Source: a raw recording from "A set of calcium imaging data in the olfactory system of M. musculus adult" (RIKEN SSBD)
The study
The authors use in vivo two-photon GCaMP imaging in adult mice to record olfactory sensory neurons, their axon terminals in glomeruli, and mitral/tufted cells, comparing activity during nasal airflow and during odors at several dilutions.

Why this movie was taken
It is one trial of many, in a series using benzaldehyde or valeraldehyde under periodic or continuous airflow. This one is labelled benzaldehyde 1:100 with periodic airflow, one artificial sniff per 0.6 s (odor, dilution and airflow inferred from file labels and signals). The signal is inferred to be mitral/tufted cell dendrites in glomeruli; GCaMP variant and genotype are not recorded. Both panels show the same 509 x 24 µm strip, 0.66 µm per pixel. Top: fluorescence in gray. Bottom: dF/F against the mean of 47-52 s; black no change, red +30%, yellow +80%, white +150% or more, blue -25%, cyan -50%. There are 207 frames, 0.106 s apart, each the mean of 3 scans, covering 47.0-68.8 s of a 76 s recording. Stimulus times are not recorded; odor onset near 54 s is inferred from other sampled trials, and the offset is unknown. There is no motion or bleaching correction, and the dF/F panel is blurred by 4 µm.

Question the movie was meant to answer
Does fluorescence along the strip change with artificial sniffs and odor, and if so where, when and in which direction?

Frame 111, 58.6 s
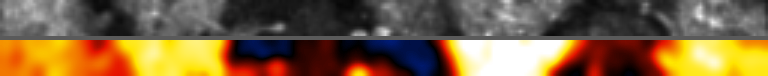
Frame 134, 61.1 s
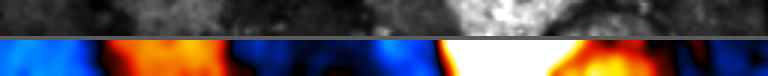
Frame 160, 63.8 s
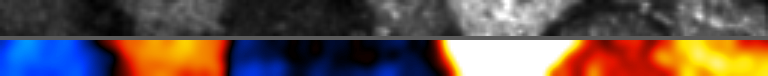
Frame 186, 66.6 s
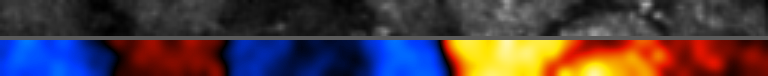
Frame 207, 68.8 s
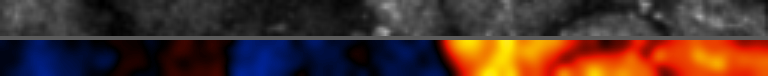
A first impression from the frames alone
Undershoot after odor follows airflow drive rather than the size of the odor response. Seen: the end domain (clear odor response) and the mid-strip glomerulus (almost none) show the deepest falls after 60.7 s, while the paired domains, with much larger early odor responses, dip only weakly. The end domain goes below its pre-odor troughs, lies nearly flat, then regains rhythm. Established: in other work, olfactory receptor neurons carry airflow and odor responses through a shared cAMP cascade. Inference: odor may cross-adapt the airflow response, so undershoot would expose a large tonic plus sniff-driven component of resting calcium. Odor that inhibits these receptors, or central inhibition, could also do it.

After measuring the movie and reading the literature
After-odor dip depends on odor, not airflow alone
After a smell ends, two scent-processing clusters in one mouse's brain fell below their resting activity and responded less to each puff of air, but in one of them the fall was deep after one odor and nearly absent after another despite the same airflow response, so airflow response alone does not set it.

What cannot be tested comes first: these movies do not show where the post-odor fall arises. There are no receptor terminals and no continuous-airflow benzaldehyde trial.

Each artificial sniff raises fluorescence clearly in the end domain and a mid-strip glomerulus before odor. The first reader saw both fall below rest after benzaldehyde and proposed that the fall follows airflow drive, not odor response.

The falls are real. The end domain's lowest one-cycle mean is -0.65 against -0.07 before odor, and its rhythm shrinks from 0.64 to 0.17. Mid-strip reaches -0.43, its rhythm going from 0.66 to 0.42. A second benzaldehyde trial agrees (1 of 1), as do split regions. Drift, focus, saturation, repeated frames and averaging do not explain them. The contrast with the paired domains is less secure: with offset removed the left one dips as far as mid-strip, though noisily.

The proposed rule fails as a general one. Of three regions with strong pre-odor rhythm, over four periodic trials, a clear lasting dip appears in 6 of 12: end domain 2 of 4, mid-strip 4 of 4, right domain 0 of 4. The sharpest test is within the end domain. Its rhythm is about 0.65 in all four trials, yet it drops at offset after benzaldehyde (-1.07, -1.02) and not after valeraldehyde (+0.03, +0.04). Benzaldehyde excites it; valeraldehyde mildly suppresses it. Mid-strip dips after both odors. Under continuous airflow, without pre-odor rhythm, it is already about -0.14 during valeraldehyde and stays there, in 2 of 2 trials. That depression is shallower than in periodic trials, and continuous air may still drive receptors, so cross-adaptation is not excluded.

In the end domain after benzaldehyde, level and rhythm recover together (detrended r 0.90 and 0.93), as if one gain scaled both. Mid-strip gives 0.92 and 0.28, and valeraldehyde trials show no such coupling. Adaptation of receptor neurons that have just signaled odor is the leading inference for the end domain. Bulb inhibition remains open, and indicator nonlinearity could contribute. The right domain, airflow-driven and odor-excited but without a lasting dip, speaks against any simple rule.

The nearest opened paper reports suppression below baseline in mitral/tufted glomeruli matched by reduced glutamate. Odor cross-habituation of peripheral origin, a shared odor and mechanical cascade and airflow-driven resting activity are also in print. What is left is an odor-dependent dip in one glomerulus with constant airflow rhythm. The probable source, Iwata et al. 2017, was unreadable and may plot it.

Next: receptor-terminal imaging and continuous-airflow benzaldehyde in the same glomeruli.

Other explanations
1. Central inhibition, within the glomerulus or from active neighbors. For: the wedge beside E stays at +6.9 to +7.1 after benzaldehyde. Against the wedge as sole source: E dips after valeraldehyde, when the wedge is not odor-active (-0.09, -0.08); the right domain stays high there and could contribute. Untested. Likelihood 0.35 in A, 0.40 in E.
2. Odor lingering as a receptor inhibitor. For: valeraldehyde lowers A with odor pulses under continuous flow, and E is below baseline during odor. Against in A after benzaldehyde: excitation comes first. Likelihood 0.10 in A, 0.25 in E.
3. Airflow disturbed by valve switching. For: some domains show a changed cycle near 61 s. Against: the dip lasts over 6 s, is odor-specific, and rhythm stays near 1.67 Hz. 0.05 for the lasting dip.
4. A and E fall visibly because resting signal is high and offset dilutes dim domains. Contributor to the between-glomerulus contrast, 0.6 (supported by C after offset removal); cannot explain A differing between odors.
5. Motion, focus, bleaching: below 0.03.

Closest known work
Nearest: PMC8059884 (passages opened): glutamate and calcium imaging in mouse M/T glomeruli; suppressive calcium responses nearly always came with reduced glutamate, with receptor-neuron adaptation, receptor inhibition or reduced external tufted drive offered as causes. Same: suppression below baseline in M/T glomeruli, same candidate causes. Differs: passages read do not compare post-odor falls with airflow rhythm. What is left as new: one glomerulus with unchanged airflow rhythm dipping after one odor and not another, with level and rhythm recovering together.
PMC4585128 (opened): 30-s odor reduces later M/T odor responses, with cross-habituation attributed to receptor-neuron adaptation. Differs: odor probe, minutes.
PMC7198493 (opened): mechanical and odor stimuli share a cAMP pathway; puffs silence OMP-deficient cells. Differs: no post-odor dip in wild-type bulb in passages read.
PMC13116878 (opened): airflow contributes to glomerulus-specific basal activity. Differs: no second-scale post-odor dip in passages read.
PMC3578271 (opened): OFF and inhibited juxtaglomerular cells, some with rebound. Differs: cell type, and inhibited cells resume quickly.
PMC7335155 (opened): receptor antagonism, mentions inhibitory responses. PMC6597857 (opened): inhalation-linked suppression, also with clean air. PMC11908152 (opened): no match for offset terms.

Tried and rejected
Rank correlation over 8 regions: weak and confounded by persistent activity in B, F, G and H. A general rule for airflow-driven glomeruli: rejected (6 of 12 region-trials). Gain coupling as a general rule: not supported outside benzaldehyde A and one E trial. Its high raw r partly reflects a shared time trend, so detrended values are given. Wedge inhibition as sole cause of E: rejected. Motion, bleaching, missing airflow: rejected for the lasting dip. Motion script first failed, redone. All 10 searches used; source paper not retrievable.

